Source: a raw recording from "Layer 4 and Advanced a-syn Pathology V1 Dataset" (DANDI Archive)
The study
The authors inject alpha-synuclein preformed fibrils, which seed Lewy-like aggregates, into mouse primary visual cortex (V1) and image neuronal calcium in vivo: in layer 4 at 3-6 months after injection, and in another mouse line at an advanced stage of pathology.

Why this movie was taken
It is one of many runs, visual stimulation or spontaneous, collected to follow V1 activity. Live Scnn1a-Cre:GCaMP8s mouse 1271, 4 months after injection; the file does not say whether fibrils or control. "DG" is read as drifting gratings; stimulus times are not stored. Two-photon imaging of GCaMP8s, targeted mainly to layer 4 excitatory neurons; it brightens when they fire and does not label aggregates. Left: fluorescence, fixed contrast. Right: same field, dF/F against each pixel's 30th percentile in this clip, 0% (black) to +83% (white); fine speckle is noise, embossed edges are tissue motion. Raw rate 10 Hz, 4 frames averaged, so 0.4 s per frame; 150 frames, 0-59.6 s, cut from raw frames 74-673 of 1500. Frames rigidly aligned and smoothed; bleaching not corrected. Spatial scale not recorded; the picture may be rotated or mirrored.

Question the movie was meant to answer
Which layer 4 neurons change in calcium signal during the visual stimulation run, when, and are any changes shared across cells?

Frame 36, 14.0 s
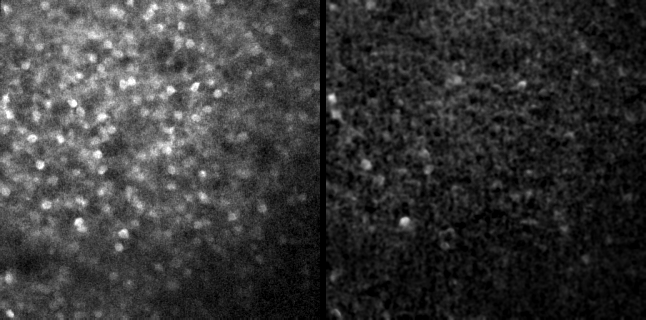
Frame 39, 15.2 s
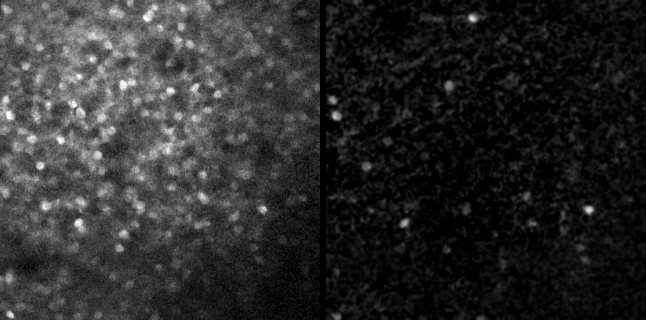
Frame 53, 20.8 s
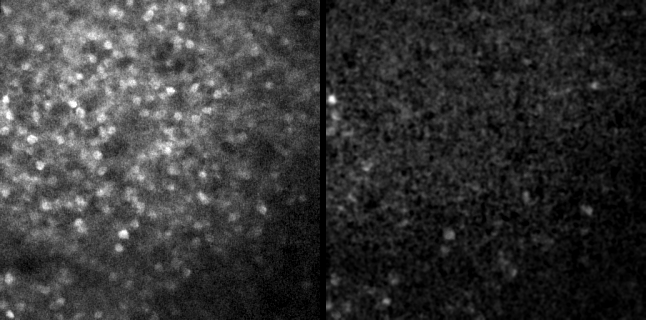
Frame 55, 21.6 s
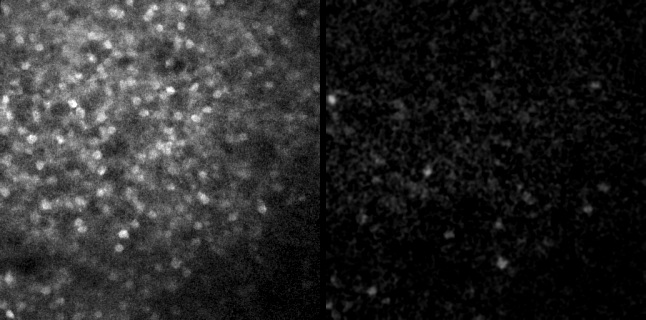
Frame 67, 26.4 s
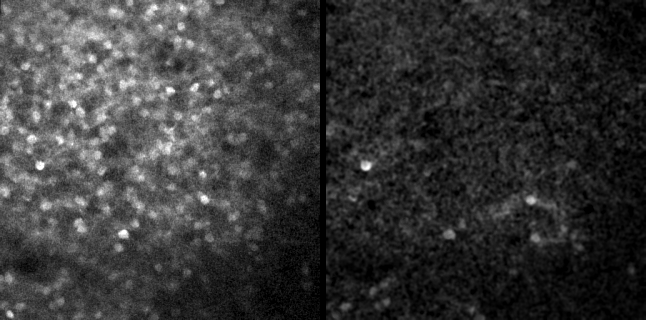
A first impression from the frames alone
One neuron fires at near-regular intervals of about 4 s or a multiple of it. Seen: the soma that flashed at 13.6 s and 21.6 s sits at the same place as the one in repeated bouts at 29-42 s, a link the notes did not make. Its peaks fall near 13.6, 21.6, 29.2-29.6, 33.6, 37.2-37.6 and 41.2 s. The gaps are about 8, 8, 4, 4, 4 and 4 s, as if one clock near 3.9-4 s ran with two missed beats early on. It dims clearly between the sampled peaks (32.0, 35.6, 38.8 and 40.8 s). Pooled onsets showed no 3-4 s rhythm, but pooling could hide one cell that follows a stimulus cycle. Inference: it may answer most presentations of a repeating grating cycle, so be broadly tuned or driven by onset or offset, with its gain rising after 28 s. A slow intrinsic or network rhythm is the alternative. The series was picked after the fact and is short.

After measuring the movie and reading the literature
Neuron fires on a four-second stimulus beat
One cell in a mouse's visual cortex lit up in 8 of 15 four-second cycles, nearly always at the same point of the cycle, and the same four-second beat appears in all 5 visual stimulation clips we opened but not in the 1 spontaneous clip, so the cell is most likely following the visual stimulus.

One layer 4 neuron in this run brightens repeatedly at one place. The soma that flashed at 13.6 and 21.6 s is the one active at 29-42 s; its centroid stays within about 2 pixels. After neuropil correction its on-beat peaks are 30-73% above baseline against 6% noise. The reader's times are right but incomplete. An event at 25.6 s fills one supposed missed beat; later three beats are empty, a small event at 48.0 s falls off the beat, and one at 57.6 s returns to it. In all, 8 of 15 cycles hold an event, and 8 of 9 events begin at 0.27-0.84 s of a 4 s cycle.

Taken alone this would not convince: with any period allowed, chance does as well in 11-24% of trials. The stimulus log and full run, the decisive tests, are not available. Other recordings supply the next best. In 4 of 4 further stimulation clips, from this mouse and three others, 4 s is the strongest line in the population's rises. The phase agrees on the run clock (resultant 0.90, p = 0.008, 5 clips) and not on the clip clock (0.27). Strictly locked ROIs number 8, 14, 32, 17 and 5, against 0 of 286 in the one spontaneous clip; full neuropil subtraction leaves 7, 7, 23, 3, 6 and 0. Two cautions: the main clip's pooled signal is only rank 15 of 55 at 4 s, and the target passes the looser locking threshold, not the strict one.

Could processing make this? Averaging four frames and cutting 60 s cannot set a shared run-clock phase across different cuts, and the six larger events other than 57.6 s last 2-5 averaged frames, so they are not aliased flicker of a faster beat. Exactly 15 cycles fit in the excerpt, which favours the 4.0 s bin, but other bins fit equally. The beat's amplitude grows with tissue brightness, unlike a light leak.

The ordinary explanation is therefore best: the neuron follows a 4 s stimulus cycle. That this is the grating sequence is inferred. An intrinsic rhythm is unlikely, though the spontaneous clip would reveal a single cell like this only in 49 of 286 trials. Whether the cell answers onset, offset or a late phase is untested: it rises later than most locked cells in other clips, but 4 of 8 in its own clip rise at similar times. Gain rises after 28 s and lapses after 42 s, for unknown reasons.

Broadly tuned, grating-driven layer 4 cells are well known (PMC7092962). Nothing here bears on synuclein, since treatment is unknown. What remains useful is the recovered cycle, which lets others fold these unlabelled runs.

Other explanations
Chance regularity in a cell picked after the fact (about 6%): for, p = 0.11-0.24 alone, 7 of 15 cycles missed; against, 4 s was fixed by 4 other movies and the cell ranks 2nd of 264. Intrinsic or network 4 s rhythm (about 3%): against, shared run-clock phase across 5 clips of 4 mice and no line in 1 spontaneous clip; the spontaneous clip is weakly informative for a single cell. Monitor light leak or other display artefact (about 1%): for, even the dimmest 3% of pixels carry the beat in stimulation clips (ratio 5.8-43 to neighbouring frequencies; 1.2 in the spontaneous clip); against, its amplitude grows with brightness (main 0.33 to 1.85 counts) as tissue signal would and a uniform leak would not, and the target's events are a local 30-73%. Neuropil or motion: same rhythm at all neuropil coefficients; motion not at 4 s. Neighbouring soma: excluded by centroids. Within stimulation: offset/blank response, late grating response, or response at one phase of a slow grating.

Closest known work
PMC7092962 (nearest; passages read): two-photon drifting-grating imaging in mouse V1; about 90% of layer 4 cells respond, mean preferred response 28.9%, broad bandwidth. Same: grating-driven, broadly tuned layer 4 cells. Differs: no synuclein, 6.5 s gratings with 13 s blanks, known stimulus times, no offset result in the passages read. PMC6971207 (passages read): Scnn1a-Cre layer 4 calcium transients time-locked to grating phase reversals; differs in stimulus and has no synuclein. PMC8643497 (passages read): fibril-seeded mice, somatosensory layer 2/3, hyperreactive; no gratings. PMC9072422 (title and abstract opening only): ON/OFF domains in mouse V1. Left as new: only the recovered 4.0 s cycle and its run-clock phase for these unlabelled runs, which is a property of the protocol, not biology.

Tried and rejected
Pooled onset periodogram: at 4 s VS 0.12, p = 0.055 in the main clip, 0.25-0.31 in the other stimulation clips; its null ignores shared activity (it also flagged peaks at other periods, and in the spontaneous clip), so replaced by comparison with neighbouring frequencies. First event-shuffle test returned nothing, rewritten. Cell matching across movies of mouse 1271 failed. Measurements against my reading: spontaneous population phase is 2.64 s and all 5 of its loosely locked ROIs lie at 2.1-3.1 s, inside the stimulation range, though 5 is the chance number (4.7); its background ranked 4th of 55 at 4 s, but against neighbouring frequencies this is only 1.4 x, versus 7-21 x in stimulation clips; best fine-scan periods in stimulation clips spread over 3.87-4.03 s; locked counts in rec_16238921 fall from 17 to 3 with full neuropil subtraction, so part of the cell count there is shared neuropil. My earlier statement that the target is in antiphase to most locked cells does not hold inside its own clip and was narrowed.

